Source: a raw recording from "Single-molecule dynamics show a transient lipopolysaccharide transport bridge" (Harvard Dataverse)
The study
The authors film single dye-labelled subunits (LptA, B, C, D or E) of the machine that carries lipopolysaccharide (LPS) from the inner to the outer membrane of bacteria, inferred to be live Escherichia coli. Fast recordings (0.1 s per frame) are for tracking; slower ones (0.5-1.3 s) are for spot lifetimes.

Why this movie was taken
It is one of several lifetime recordings of LptC, the inner-membrane-anchored subunit, in untreated cells; similar recordings exist for other subunits. Grey is labelled LptC; tag and exact dye are unknown. TIRF lights only the side of each cell next to the coverslip, and cell outlines are not shown. No stimulus is recorded. Frames are 0.50 s apart, 0 to 74.8 s, the first 150 of 400 (200 s). The 30.7 µm square was chosen as spot-rich and enlarged to 0.080 µm per pixel, with light smoothing, a static background subtracted and fixed contrast (brightest objects saturate); there is no bleach or drift correction. Spots can vanish by bleaching, blinking or leaving the lit zone, and some may be dye stuck to the glass. Brightness and spot counts are not comparable between movies.

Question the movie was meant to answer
How long do individual LptC spots stay visible in untreated cells, and do they stay in place or move?

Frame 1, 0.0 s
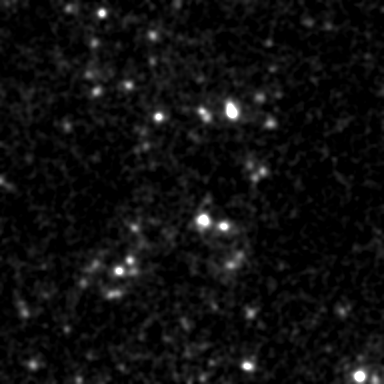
LptC is the inner-membrane link in the bridge that carries LPS out of the cell. From other work in E. coli, a single helix anchors it beside the LptB2FG transporter, which uses ATP to pull LPS from the inner membrane. LptC's periplasmic domain passes LPS to LptA, which spans the periplasm to LptDE, where LPS is inserted into the cell surface. An LptC held in a complete bridge should be nearly stationary, because the outer-membrane end barely diffuses, whereas LptC outside a bridge should wander in the inner membrane. Spot lifetimes therefore probe how long LptC stays held, up to the limit set by bleaching and blinking.

At the start, labelled LptC is sparse enough for many molecules to be seen as separate compact spots, which suggests they moved little during the exposure, though one frame cannot establish binding. Several lie within a micrometre or two of each other, in pairs and small groups, probably sharing a cell, but without outlines I cannot assign them. The few saturated spots, including an elongated one, may hold several labelled molecules or be dye on the glass. Fainter, smeared patches could be moving or out-of-focus LptC, or noise. The coming frames must separate these.

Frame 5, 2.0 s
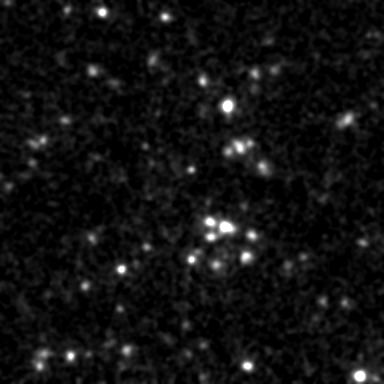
Labelled LptC is behaving as at least two populations: some molecules hold position for the full 2 s, while many others cannot be followed from one frame to the next. Several spots stay within about a spot's width throughout, as expected for LptC held in a bridge, though dye on the glass would look the same. Others start or end here: at the edge of the central group one brightens by 1.0 s and keeps its position to within about 0.1 µm at 2.0 s, whereas one beside the bright central pair has crept about 0.5 µm over the same second. Another stays until 1.5 s and is gone at 2.0 s, by release, bleaching or blinking.

Between these, fainter spots and smears rearrange every 0.5 s, probably LptC wandering in the inner membrane and pausing or passing through the lit zone. The brightest central spot broadens, becomes two-lobed and then shrinks as its neighbour enlarges. It therefore probably held several LptC molecules close together, at least one of them mobile, which makes a single stuck dye less likely there.

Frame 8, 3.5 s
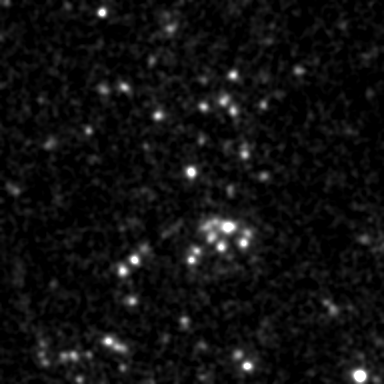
LptC keeps exchanging between brief holds and free movement in the inner membrane, and some of the brightest spots prove to be short-lived coincidences of several molecules. The saturated spot above the central cluster stretches within 0.5 s, then resolves by 3.0 s into two dimmer spots about 1 µm apart, which stay near those positions at 3.5 s. It probably was two or more LptC molecules overlapping by chance before at least one diffused away; a single dye stuck to glass would not split.

Just below, a group of spots becomes a streak at 2.5 s and then disperses, fitting mobile LptC that blurs during the exposure. In the central cluster, the left bright spot lasts until 3.0 s but is a weak smear at 3.5 s, while its right neighbour stays. Several isolated spots hold throughout, fitting bridge-bound LptC, though stuck dye remains possible. Losses could still be release, bleaching or blinking.

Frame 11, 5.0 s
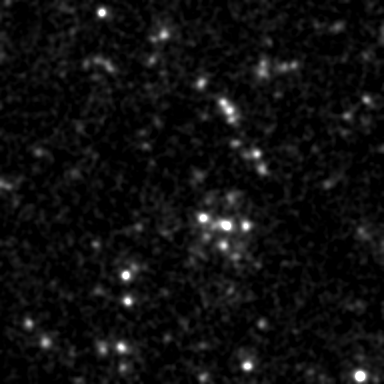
LptC is still turning over at most visible sites within a few seconds, but a few sites hold it throughout. The left bright spot of the central cluster, only a weak smear at 3.5 s, is bright again at 4.0 s and settles close to its old position by 5.0 s. A blinking dye, a returning LptC or a newcomer would all fit, so a gap in signal need not end a binding event. Its right neighbour stays. At the cluster's lower edge, the LptC that settled at about 1.0 s keeps its place through 4.5 s and is gone by 5.0 s, a hold of roughly 4 s.

The isolated spot above the cluster had been lit since 1.5 s; after its peak at 3.5 s it is dimmer in place through 4.5 s, and by 5.0 s only a faint patch remains about 0.5 µm away. One LptC held for about 3 s, briefly joined by a second, would fit, though movement within the lit zone could mimic it.

Farther up, spots rearrange along a persistent line about 2 µm long, probably mobile LptC confined to one cell's membrane. The spot near the lower edge, top spot and saturated corner spot persist unmoved; bridge-bound LptC and stuck dye remain indistinguishable there.

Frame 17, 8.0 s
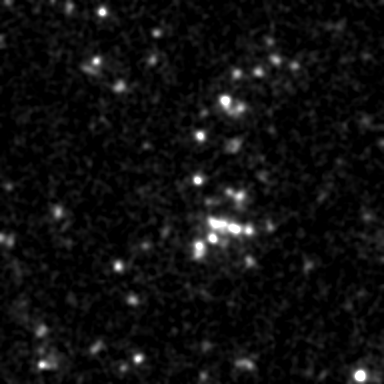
LptC keeps entering and leaving held states, and this interval catches arrivals as well as losses. Midway between the upper group and the central cluster, a compact spot appears at 6.0 s and stays put through 8.0 s, as expected if a mobile LptC were captured into a bridge. Below it, another spot appears faintly at 7.0 s and brightens by 8.0 s, perhaps as LptC settles or a second molecule joins. Recovery from a dark dye state could mimic both.

Other holds end. The spot near the lower edge loses its bright component between 6.0 and 7.0 s, but a dimmer core stays within about 0.2 µm of the same place; at 8.0 s a mobile LptC overlapping that core makes it look smeared. One of two overlapping emitters bleaching or leaving would fit, and the lasting core could be stuck dye or a held LptC. In the central cluster, the left spot is gone at 5.5 s, while its right neighbour alternately merges with and separates from another spot before the group spreads into a chain. The top and corner spots remain unchanged, as do two dim isolated ones.

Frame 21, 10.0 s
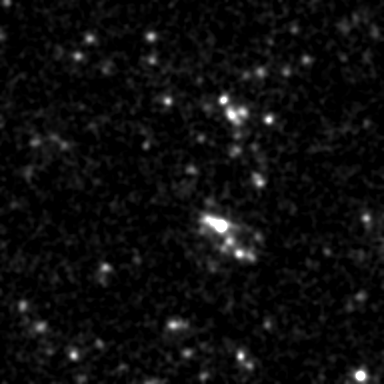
LptC capture and loss now bracket whole holds, putting some visible lifetimes at only a few seconds. The spot that arrived midway at 6.0 s stays in place through 9.0 s and is gone at 9.5 s, a hold of about 3 s. The one below it fades at 8.5 s and is lost by 9.0 s. Release fits both, but bleaching or blinking could have ended either, and a faint signal near the first site at 10.0 s suggests blinking or rebinding there.

New holds begin meanwhile: LptC appears beside the upper group at 8.5 s and stays through 10.0 s. In the row above, compact spots smear out at 8.5 s, as mobile LptC would. The central chain contracts and re-forms, so its molecules cannot be followed individually.

The long-lived top spot is fully bright at 8.0 s and absent at 8.5 s. It lies more than a micrometre from any cell traced out by moving LptC, so dye on the glass that bleached is more likely than LptC released from a bridge. The corner spot, equally isolated, stays saturated and fixed and is increasingly suspect as stuck dye.

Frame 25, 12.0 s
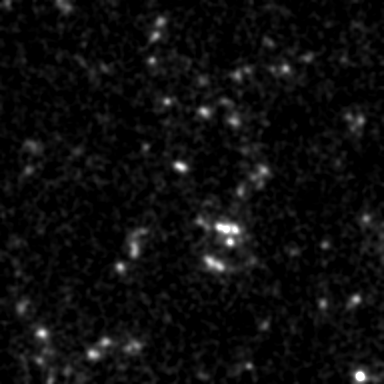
LptC shows a step between holds here, as well as arrivals and losses. Above the central cluster, a faint spot brightens in place at 10.5 s, smears at 11.0 s, then is compact again about 0.8 µm away at 11.5 s and remains there at 12.0 s. One LptC slipping free and being recaptured would fit, although a second molecule taking over is possible.

The central cluster probably loses LptC from its overlapping group: the saturated bar resolves into two lobes at 11.0 s, then shortens as its left end fades, while molecules below rearrange into a compact spot and a streak. Bleaching may contribute. To the left, a curved smear about 2 µm long appears at 12.0 s, probably mobile LptC, perhaps more than one molecule.

Beside the upper group, the isolated spot that arrived at 8.5 s keeps its position through 11.5 s, dimming toward the end, and is gone at 12.0 s, a completed hold of about 3 s. A few dim spots farther up and the corner spot do not move, but they lie away from moving LptC and are more likely dye on the glass than long holds.

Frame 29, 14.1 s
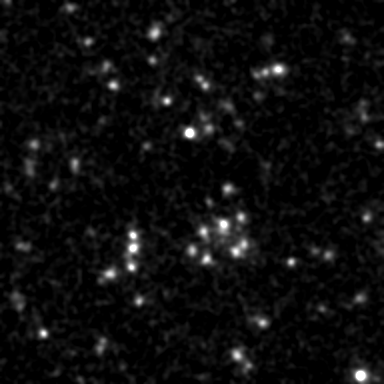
LptC that had been crowded together now spreads apart, showing that the brightest signal was several molecules passing close to one another. In the central cluster, a broad saturated patch persists through 13.6 s, then gives way to about seven compact spots spread over roughly 4 µm at 14.1 s, perhaps in more than one cell.

To the left, the curved smear did include several LptC molecules. It condenses into a saturated streak at 13.1 s, then resolves by 13.6 s into three sites along a roughly 2.5 µm line, probably one cell. All three keep their positions at 14.1 s, so these molecules may have paused or bound.

Above the cluster, the relocated spot is gone at 13.1 s, while another appears about 2.7 µm away and holds. That jump is too far for ordinary inner-membrane diffusion in 0.5 s, so they are probably different molecules.

Several isolated, unsaturated spots stay fixed throughout, fitting bridge-bound LptC or stuck dye.

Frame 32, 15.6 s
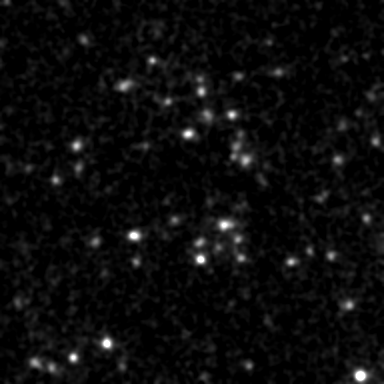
LptC pauses briefly and then moves on or disappears, so many compact spots here are not lasting holds. Along the three-site line, the middle site is lost by 14.6 s, the lower one becomes double and is faint by 15.6 s, and only the upper stays bright. That weakens the idea that all three were bound; the middle LptC may have slid into a neighbour or bleached.

In the central cluster, two spots about 1.3 µm apart merge and then form one bright compact spot by 15.1 s. The pair on the opposite side drifts apart to about 1.5 µm, fitting mobile LptC rather than two stuck dyes. The uppermost saturated signal barely moves.

Toward the lower left, a smear at 15.1 s becomes compact at 15.6 s, possibly LptC being captured, while a neighbouring spot is lost. Two spots below the cluster also smear out and fade. The corner spot remains fixed.

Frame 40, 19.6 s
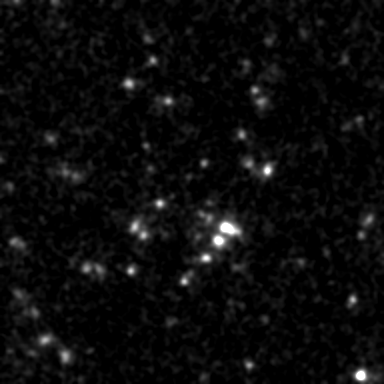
LptC continues to swap between brief holds and movement, and one site clearly captures while its neighbour loses. Above the central cluster, LptC appears as a faint tail at 17.1 s, brightens by 17.6 s and then stays fixed through 19.6 s, as expected for a molecule settling into a bridge. The adjacent site, occupied through 17.6 s, is empty at 18.1 s and faintly lit again at 19.6 s, by blinking, rebinding or a newcomer.

Other holds are shorter. A bright isolated LptC appears at 16.6 s, stays put for about a second, shifts roughly 0.35 µm at 18.1 s, dims and is gone by 19.1 s, while the saturated spot left of the cluster nearly vanishes at 18.1 s. Toward the lower left, one compact spot creeps about 1.6 µm between 15.6 and 18.1 s and another is lost, which weakens the capture suggested there.

The central molecules disperse, then regroup into an oblique row by 19.6 s, probably by chance encounters. Two dim upper spots and the corner spot remain fixed, but no LptC moves around them, so they probably mark the glass rather than cells.

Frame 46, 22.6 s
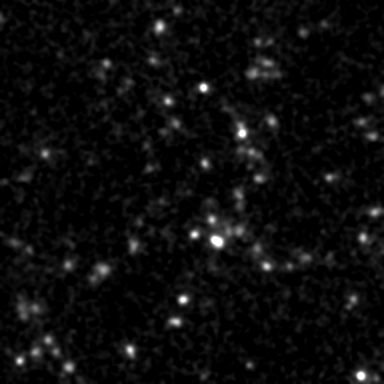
LptC continues to be held for one to a few seconds, but the oldest crowded site is now losing its molecules. In the central cluster, the uppermost saturated signal lasts through 21.1 s, dims and splits by 22.1 s, and is only faint at 22.6 s, while the site just below brightens. Several LptC molecules probably left or bleached one by one, and some may have moved to that neighbour.

Above the cluster, LptC is captured by 21.1 s, stays fixed and bright through 22.1 s, and is gone at 22.6 s. A dimmer, steady spot 1.4 µm away outlasts it, but that one lies about 0.7 µm outside the cells traced by moving LptC and may be dye on the glass. Farther right, a site that fades after 19.6 s is bright again at 22.1 s, by blinking, rebinding or a new arrival.

Below the cluster, LptC holds from 20.6 to 22.1 s, then its signal dims and stretches as if a molecule were slipping free. Toward the lower left, another settles at the end of a cell by 21.1 s, after a fainter and slightly displaced signal, and keeps its place through 22.6 s. The corner spot remains fixed.

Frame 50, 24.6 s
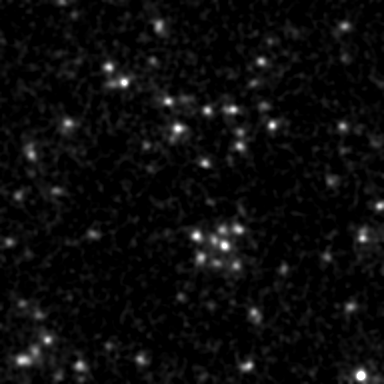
LptC shows both condensation into holds and release from them here, and most new holds still last only about a second or two. In the upper left, LptC that was a faint smear is compact and bright by 23.1 s and stays fixed through 24.6 s, fitting capture into a bridge. To the left of the central cluster, an elongated signal also condenses in place at 23.1 s but is gone by 24.1 s.

Below the cluster, two LptC spots disappear between 24.1 and 24.6 s, leaving only a faint trace near one. The upper had stayed put, while the lower had shifted about 0.7 µm. Losing both together could be chance, or one cell lifting from the lit zone, so disappearance need not mean release.

The saturated central signal breaks into dimmer spots at 23.6 s, briefly overlaps again, then becomes about eight over 3–4 µm at 24.6 s, fitting LptC molecules that repeatedly meet and separate. Two isolated spots above the cluster and the corner spot remain fixed.

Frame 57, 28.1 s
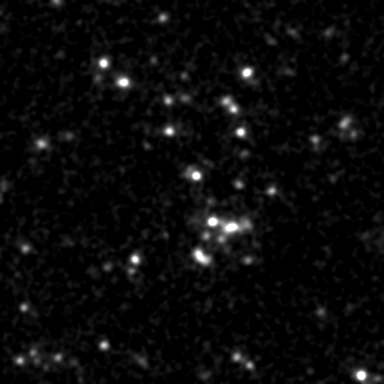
LptC is now settling into several holds that outlast the one-second pauses around them. In the central cluster, molecules blurred at 25.1 s give a compact, saturated spot by 25.6 s, which stays fixed through 28.1 s while its neighbours merge, stretch and disperse. Capture of LptC into a bridge would explain a molecule that stays still in such a crowded membrane. In the upper left, the LptC that settled at 23.1 s also keeps its place.

Above the cluster, a site lit since 22.1 s and dimmed at 24.6 s is bright again at 25.1 s and holds through 28.1 s. Another brightens in place from 25.6 s, about 0.7 µm from a site lost at 25.1 s, so one LptC may have been released and recaptured, or replaced.

The steady dim spot there fades at 27.1 s and is gone at 27.6 s, just as LptC settles about 1.2 µm away. Both were visible together at 27.1 s, and the lost spot lay outside the traced cells, so it was probably dye bleaching on the glass, unrelated to the arrival. Left of the cluster, LptC stays nearly fixed from 26.1 s, then stretches and shifts about 0.8 µm by 28.1 s, perhaps slipping free. The corner spot is unchanged.

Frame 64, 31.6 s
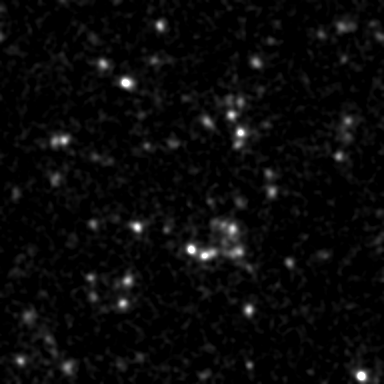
LptC gives one of its clearer completed holds here. In the central cluster, the saturated spot that settled at 25.6 s stays fixed through 31.1 s, then is only a weak smear at 31.6 s. That is a hold of about 5.5 s with an abrupt end, as expected if a single LptC bleached or was released, though blinking is possible. Just below, mobile LptC resolves into two compact sites about 1.2 µm apart by 30.1 s; both are still occupied at 31.6 s, probably new captures.

Above the cluster, a held spot dims in place by 29.1 s and is lost by 31.1 s, while its partner drifts away. Two sites go dark and relight: the upper-left one vanishes at 28.6 s and returns by 31.1–31.6 s, and one right of the cluster is empty at 28.6–29.1 s, then lit at 30.1 s. Returns this precise suggest blinking, or rebinding at a lasting bridge, so single visible spells may underestimate binding. The corner spot is unchanged.

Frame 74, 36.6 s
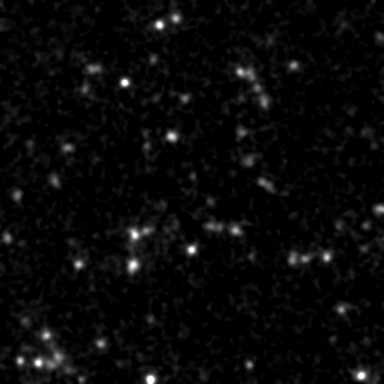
LptC loses several holds within about a second here, while neighbouring molecules stay put. In the central cluster, the two sites captured by 30.1 s keep their positions through 35.6 s; the right one is gone at 36.1 s, a hold of about 6 s, while its partner 1.2 µm away is still held. A third LptC, appearing about 2.4 µm above them at 33.6 s, stays fixed through 36.1 s and is lost by 36.6 s. In the upper column, a site bright since 25.1 s and mostly lit since 22.1 s is only a faint trace at 36.6 s. Release, bleaching or blinking could end each; the surviving left site argues against field-wide drift or defocus.

Beside these, mobile LptC forms an arc at 33.1 s, condenses by 34.1 s and has disappeared by 35.6 s. Above the cluster, one site is bright at 32.6–33.1 s, dark by 35.6 s and relit at 36.6 s, another case of blinking, rebinding or replacement. New holds begin near the lower edge by 35.1 s. Near the top, an LptC that settled inside a cell at about 31.6 s stays fixed, as do the upper-left molecule and the corner spot.

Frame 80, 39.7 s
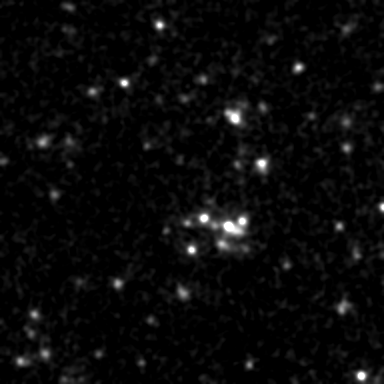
LptC condenses from blurred motion into a hold while a neighbouring site stays occupied. In the central cluster, mobile LptC fuses into a streak about 2.8 µm long at 37.7 s. Distinct sites then emerge: one stays fixed from 38.2 through 39.7 s, but its partner about 1 µm away lasts only from 38.7 to 39.2 s. The isolated spot just left of them, the surviving 30.1 s capture, is lit in every frame, so that hold has reached about 9.5 s.

Above the cluster, a diffuse signal at 39.2 s becomes compact in place at 39.7 s, probably LptC being captured. Another bright spot creeps about 0.8 µm between 38.2 and 39.7 s, so compactness alone does not show binding.

Right of the cluster, three LptC spots in a row are all lost between 37.1 and 37.7 s. One cell leaving the lit zone could explain that better than three independent releases. The upper-left molecule, held since 23.1 s, the one near the top, held since 31.6 s, and the corner spot remain fixed.

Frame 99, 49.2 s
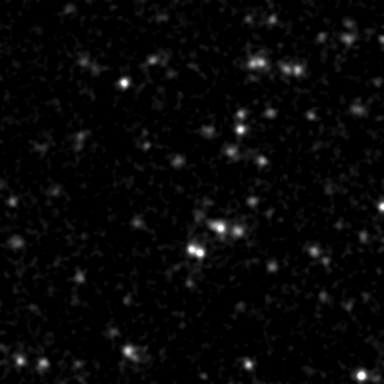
LptC gives several long holds here, beside molecules that keep dispersing and regrouping. The isolated spot at the lower left of the central cluster, the 30.1 s capture, stays lit at one position throughout, so that hold has reached about 19 s. Two others are longer: the upper-left molecule has been fixed since 23.1 s and the one at the lower-left cell end since 21.1 s. All lie in or at the edge of cells traced by moving LptC, which favours bridge-bound molecules, but dye stuck beside a cell is not excluded. By 47.7 s a second LptC appears about 0.75 µm from the central hold and brightens in place by 49.2 s, as expected for a second capture nearby.

The rest of the cluster fades to a smear at 42.7 s, then shows compact saturated spots at 44.2 s. Since the isolated neighbour stays bright, mobile LptC spreading and re-pausing fits better than defocus. One site there is held at 46.2 and 47.7 s but empty at 49.2 s.

Above the cluster, one site blurs by 41.2 s, is relit at 44.2 s, dark at 46.2 s and occupied again by 47.7 s, through blinking, rebinding or replacement. Near the top, the LptC held inside a cell since about 31.6 s is bright at 45.7 s and absent at 46.2 s, a completed hold of about 14 s. The corner spot remains.

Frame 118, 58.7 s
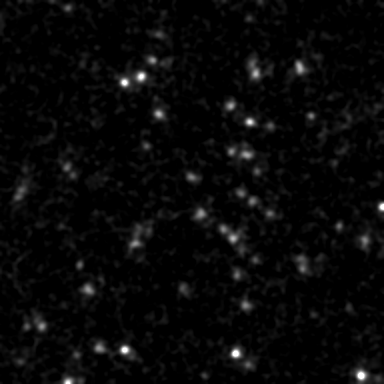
Several of LptC's longest apparent holds end here, while new ones begin elsewhere. The lower-left site of the central cluster dims at 50.7 s and is empty at 51.2 s, closing a hold of about 21 s since 30.1 s. Its partner and several neighbours are lost by 52.2 s too, although one nearby spot stays, so release, bleaching or part of a cell leaving the lit zone could each contribute. A spot returns within about 0.2 µm of the partner's site at 54.2 s but is gone by 55.7 s. At the lower-left cell end, the spot fixed since 21.1 s is still bright at 58.2 s and only a trace at 58.7 s. That 37 s spell ends abruptly, as for a single emitter bleaching or being released; stuck dye at the cell's edge remains possible.

The cluster becomes crowded and saturated at 55.7 s, forms a ring-like chain at 57.2 s and is dispersed and dimmer by 58.7 s, fitting mobile LptC meeting and separating.

Above it, LptC disappears from one site and a spot appears about 0.95 µm away by 52.2 s, then stays fixed through 58.7 s. This could be release and recapture, or a replacement molecule. Near the lower edge, another new hold lasts from 55.7 s. The upper-left molecule and corner spot are unchanged.

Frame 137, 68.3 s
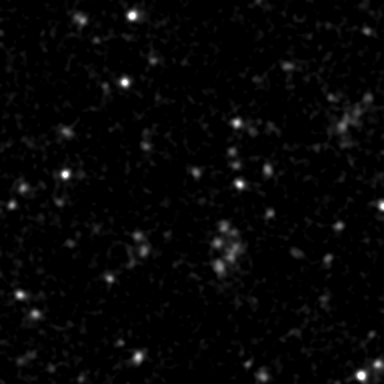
LptC still splits into long holds and rapid exchange, and a held molecule's neighbours come and go without dislodging it. In the upper left, the spot fixed since 23.1 s stays lit in every frame, now for about 45 s. Its partner is absent at 60.2 s, back by 61.7 s and gone at 65.3 s, and another spot sits beside it only at 66.8 s. To the left, a spot drifts about 0.3 µm into place from 61.7 to 63.3 s and then remains fixed at 68.3 s, fitting capture into a bridge. A second bright spot appears near the top at 64.3 s and also stays, but it lies about 1.7 µm from any cell traced by moving LptC, so it is probably dye or labelled protein landing on the glass.

Above the central cluster, a site held from 63.3 s saturates at 65.3 s, then dims in place, probably as a second, mobile LptC passes over it. Near the lower edge, the hold that began at 55.7 s is lost by 66.3 s after about 10 s, through release, bleaching or blinking.

In the cluster, a saturated spot at 60.2 s gives way to several by 61.7 s. By 68.3 s about six dim spots span roughly 3 µm, as expected for mobile LptC that meets and separates. The corner spot is unchanged.

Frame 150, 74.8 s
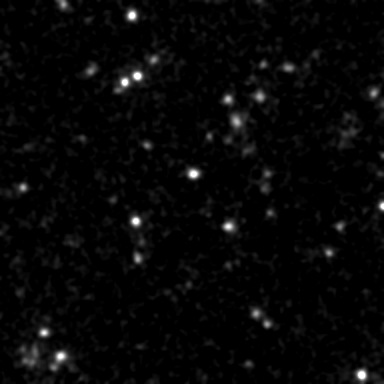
LptC still divides into long holds and rapid exchange at the end of this excerpt, and new molecules keep arriving despite bleaching. In the upper left, the LptC held since 23.1 s keeps its position in every frame, for about 52 s so far, while neighbours flank it at 69.3–70.3 s, disappear, and one returns about 1.1 µm away at 74.8 s. The hold to the left, begun by 63.3 s, is gone by 70.3 s, through release, bleaching or blinking. The bright spot near the top has lasted 10.5 s, but it lies outside the cells and probably reports stuck dye rather than a bridge.

In the central cluster, mobile LptC forms a smear at 73.8 s, and one compact spot remains at 74.8 s. Left of it, two LptC spots change spacing from about 1.4 to 3 µm along one line, probably moving within one cell. Above, a bright spot arrives by 73.8 s within about 0.2 µm of a dim site last lit at 68.3 s, perhaps blinking or rebinding. The corner spot and a dim one right of the cluster stay fixed with no LptC moving around them, so dye on the glass is likelier than bridge-bound LptC.

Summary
LptC links the inner-membrane LPS transporter to the periplasmic bridge. In other work, outer-membrane proteins do not diffuse over minutes [PMC11912417], so a complete bridge should hold LptC nearly still, whereas a model inner-membrane protein diffuses at about 0.4 µm²/s [PMC4276291]. The movie fits both states, although no bridge was visible. Over the excerpt, mobile LptC traced out rod-shaped cells; the central cluster is several rods lying side by side. Most LptC in them could not be followed for long: about 94% of some 2,050 visible spells lasted under 3 s. A minority stayed fixed: 25.6–31.1, 30.1–50.7, 31.6–45.7 and 55.7–65.8 s, 21.1–58.2 s at a cell end, and 23.1 s to the end in the upper left. Molecules in the cluster repeatedly crowded and dispersed (10.0–14.1, 19.6–24.6 and 55.7–58.7 s). Fewer spots were visible late (about 41 per frame at first, 27 at the end), as bleaching predicts. Several fixed spots lay off the cells, including the corner object, the early top spot (lost by 8.5 s) and one that arrived near the top at 64.3 s; these are probably dye or protein on the glass.

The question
Partly answered. LptC does both: most moves or blurs between frames, and some stays put. Within cells, 117 of about 2,050 spells lasted at least 3 s, though about 30 such runs also appear when frame order is shuffled, which keeps lasting sites but breaks true continuity. Twenty-one lasted at least 5.5 s and seven at least 10 s. The longest completed spell was 37 s, and the upper-left one exceeded 51 s, cut off by the excerpt. Two other untreated LptC recordings gave similar proportions of 3 s spells (about 5 and 7%). Per area, spells of at least 3 s were roughly 14 times commoner inside cells than outside, so most probably belong to LptC in cells. For spells of at least 10 s the excess was only about twofold, so roughly half could be background. Splitting and spreading at 2.5–3.5 and 13.6–14.1 s show movement best. Bleaching, blinking, exchange or exit from the lit zone could end or alter any spell, so these are visible lifetimes, not binding times.

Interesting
1. Some sites went dark and relit (28.1–31.6, 32.6–36.6 and 41.2–47.7 s). LptC may rebind at a lasting bridge, or the dye may blink. I am confident of the relighting but not of its cause. Measure blinking in fixed cells, and image LptC with a second-colour LptD.

2. Fixed spots outside the cells last longest relative to their number, and new ones keep landing. Two dim ones stay lit for the whole 74.8 s, and the lower-edge site keeps a dim core throughout after its bright component goes at 6.0–7.0 s. Such emitters would lengthen apparent LptC lifetimes if counted. Confidence that they are off-cell is high for most, but low at cell ends such as the lower edge. Image cell outlines and unlabelled cells exposed to dye, and exclude spots outside cells.

3. LptC repeatedly crowded in the central cluster. Chance meetings within closely packed neighbouring cells are the simplest explanation. In other work LptD sits in islands in the outer membrane [PMC11912417], so bridge-rich regions are a weaker possibility. I am fairly sure of the crowding. Compare encounter rates with simulated diffusion inside outlined cells, and co-image LptD.

